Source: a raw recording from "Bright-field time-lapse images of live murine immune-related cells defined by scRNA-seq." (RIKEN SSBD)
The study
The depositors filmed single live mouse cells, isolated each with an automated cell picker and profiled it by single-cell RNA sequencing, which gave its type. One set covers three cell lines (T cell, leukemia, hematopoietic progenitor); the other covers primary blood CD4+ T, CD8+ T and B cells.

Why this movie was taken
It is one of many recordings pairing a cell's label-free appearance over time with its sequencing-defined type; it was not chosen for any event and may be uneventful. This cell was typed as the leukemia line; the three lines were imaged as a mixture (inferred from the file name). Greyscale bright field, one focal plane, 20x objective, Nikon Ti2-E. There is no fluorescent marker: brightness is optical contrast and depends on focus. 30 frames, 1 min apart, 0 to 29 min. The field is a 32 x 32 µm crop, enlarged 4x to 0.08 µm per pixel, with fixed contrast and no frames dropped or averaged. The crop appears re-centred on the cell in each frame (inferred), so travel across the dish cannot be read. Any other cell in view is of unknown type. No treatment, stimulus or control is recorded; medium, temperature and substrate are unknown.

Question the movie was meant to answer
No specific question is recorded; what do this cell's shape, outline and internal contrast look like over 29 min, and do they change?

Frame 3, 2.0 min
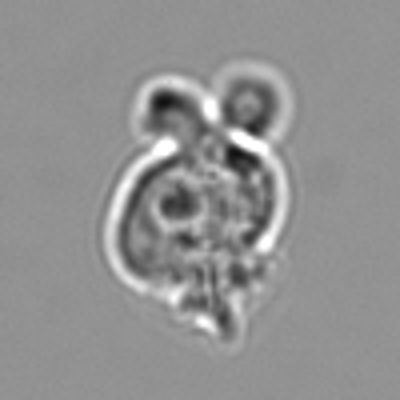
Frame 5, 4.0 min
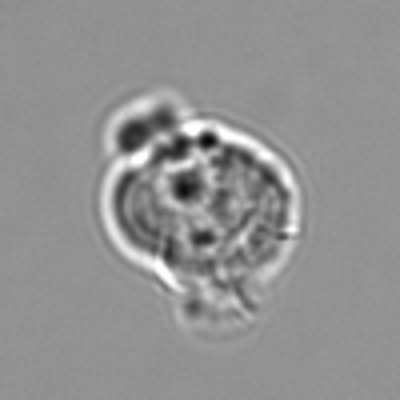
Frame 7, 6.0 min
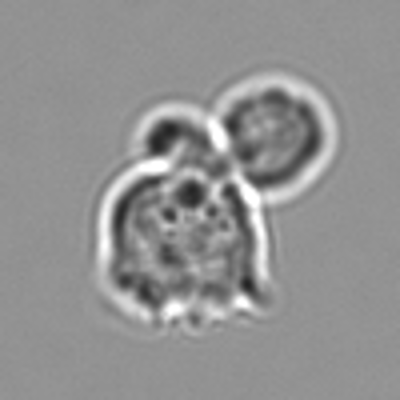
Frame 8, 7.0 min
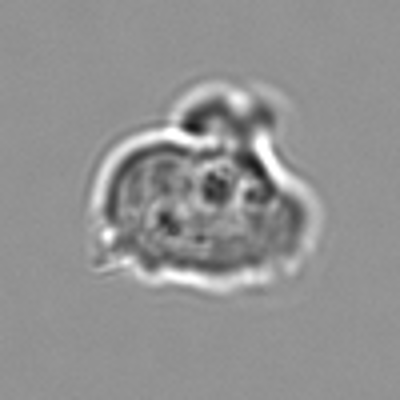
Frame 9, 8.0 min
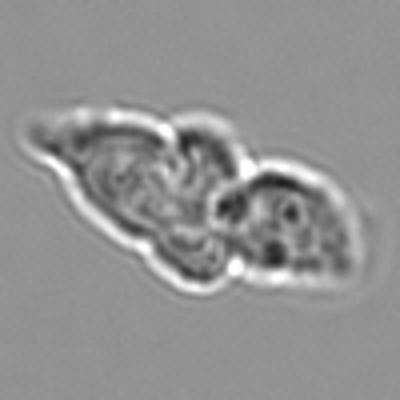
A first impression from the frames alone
Each second compartment arises next to the same lobe, as if the cell had a fixed hinge. Second bodies or large lobes appear beside the side lobe: the second lobe at 2 min, the 8 µm sphere at 6 min, the partner body at 8-13 min, the inclusion-bearing compartment at 16-18 min, the round body at 21 min, the second lobe at 22 min and the pear-shaped compartment next to the dark cap at 27 min. Randomly placed cortical weakness would not favour one neighbourhood. A local weak or contractile cortical domain could act as a reusable hinge; equally, a second cell permanently stuck near the lobe could swing in and out of view. The notes do not point out this recurrence.

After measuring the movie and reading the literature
New bulges keep forming beside one lobe
In one mouse leukemia cell, in all 14 of the 30 one-minute frames where a large second bulge could be measured, it stood beside the same lobe; one polarised cell bulging at an existing crease is the likeliest reading, but a second small cell stuck there has not been ruled out.

This one mouse leukemia cell carries a small dark lobe in almost every frame, and from time to time a larger second bulge stands beside it. The tests that would decide what the bulge is, a DNA dye and live myosin and actin reporters, cannot be run on a bright-field movie. One cell or two, and any cause, are therefore inferred.

The adjacency holds. In 14 of 14 measurable frames, forming seven episodes, the bulge lies 29-77 degrees from the lobe. Random placement is unlikely (p=0.006, or 0.02 with episodes merged), but the first reader chose the episodes and I placed the points by hand. Ten of ten deepest notches, found without choosing episodes, lie 45-99 degrees from the lobe. 'Each' and 'fixed' go too far: the bulge is on one side until 18 minutes and on the other later, and smaller bulges form elsewhere.

The bulge is probably part of the cell. In four of four episode groups the main body's volume proxy shrank when the bulge was out, with a slope of -0.87 and a block-bootstrap range of -1.49 to -0.27. Lobe and bulge share an outline at 11-13 minutes, and a dark inclusion changes sides (identity by eye). Against this, the slope falls to -0.42 without three frames, total area grows when the bulge is out, and my two-cell control failed to separate two truly touching cells. The bulge is a closed sphere at 6 and 9-10 minutes, with its own spikes at 9-10, and outlines overlap at 14 and 20-21 minutes. A second small cell above or below the first could produce all of this in a single focal plane; I give it about 27%. Re-centring of the crop cannot create the adjacency.

Why there? The weak-halo, spiky edge lies more than 90 degrees from the lobe in 26 of 28 frames, a measure partly biased by the lobe's own halo. The cell seems to have an axis with the lobe at one pole; which pole leads is unreadable. The nearest paper opened says blebs form readily at concave flanks of protrusions and can be consecutive. That suffices without a special hinge, though Dictyostelium uropod flanks do not bleb.

None of five other movies shows the lasting lobe with a recurring neighbour; one leukemia cell, plate12_22, bulges side by side in a few frames at moving sites. The claim covers one cell. The record does not mention it and no paper was found. What remains new is only the size of the compartment and the repeated use of one lobe's flank.

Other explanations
1. A second small or sister cell stuck beside the lobe, sliding over or under the main body: about 27%. For: closed 8 µm sphere at 6 and 9-10 min, own outward spikes at 9-10 min, straight internal line in frame 15, overlapping rings in frames 21-22; offset stays on one side for 10 of 10 frames to 18 min; total area grows when it is out. Against: size trade-off in 4 of 4 groups, continuous outline, inclusion changing side; all three could be mimicked by overlap or by more than one inclusion. A nucleus-like ring is seen in the left body in frame 10, none equally clear in the right. A failed or reversed late division belongs here.

2. A special persistent cortical domain, the 'hinge', beyond polarity and a concave flank: about 8%. For: recurrence. Against: offset on both sides of the lobe; bulges elsewhere; no marker. Not tested.

3. Chance or reader selection: about 2%. Ten of ten deepest notches lie at 45-99 degrees without choosing episodes, though the lobe position is by hand.

4. Re-centring or focus artefact making the adjacency: negligible, since angles are within-frame; focus does bias late sizes.

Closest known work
Nearest, opened: PMC9337749 (passages), review of bleb positioning. Same: blebs form readily at the negatively curved flanks of protrusions, consecutive blebs occur, volume is kept. Differs: a general review, not one long-lived lobe with a compartment of up to about 8 µm. Left as new: only repeated use of one lobe's flank by such large compartments, in 1 cell.

PMC5532237 (passages opened), Dictyostelium: concave outline predicts bleb sites, blebs on either side of pseudopods. It also says uropod flanks do NOT bleb despite concavity, which counts against a simple uropod-flank reading.

PMC9037949 (passages opened): cortex gaps and high membrane energy at bleb sites; no reuse of one site in the passages read.

PMC6391022 (abstract passage opened), zebrafish germ cells: bleb inflation by cytoplasm inflow at constant total volume.

PMC2808253 (passages opened), CCRF-CEM T cells: lamellipodium and uropod; blebbing and turning after nocodazole.

PMC7010256 (passages opened): 10-38% of primary human CLL cells polarise spontaneously; bulge placement not addressed.

PMC7028084 (passages opened): blebbing in Arp3-depleted T cells; no site reuse in the passages read.

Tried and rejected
Automatic watershed split only 5 frames; hand seeds under-measure the lobe and mis-cut frame 12. Protrusion listing by opening missed the obvious compartments and was discarded; convex-hull notches found them. Independent-frame bootstrap replaced by a block bootstrap. Circular-shift p of 0 not used: with 27 shifts it cannot go below about 0.04. Very small p values with an exclusion arc not used. The two-cell control failed to separate the cells, so only its total area is used.

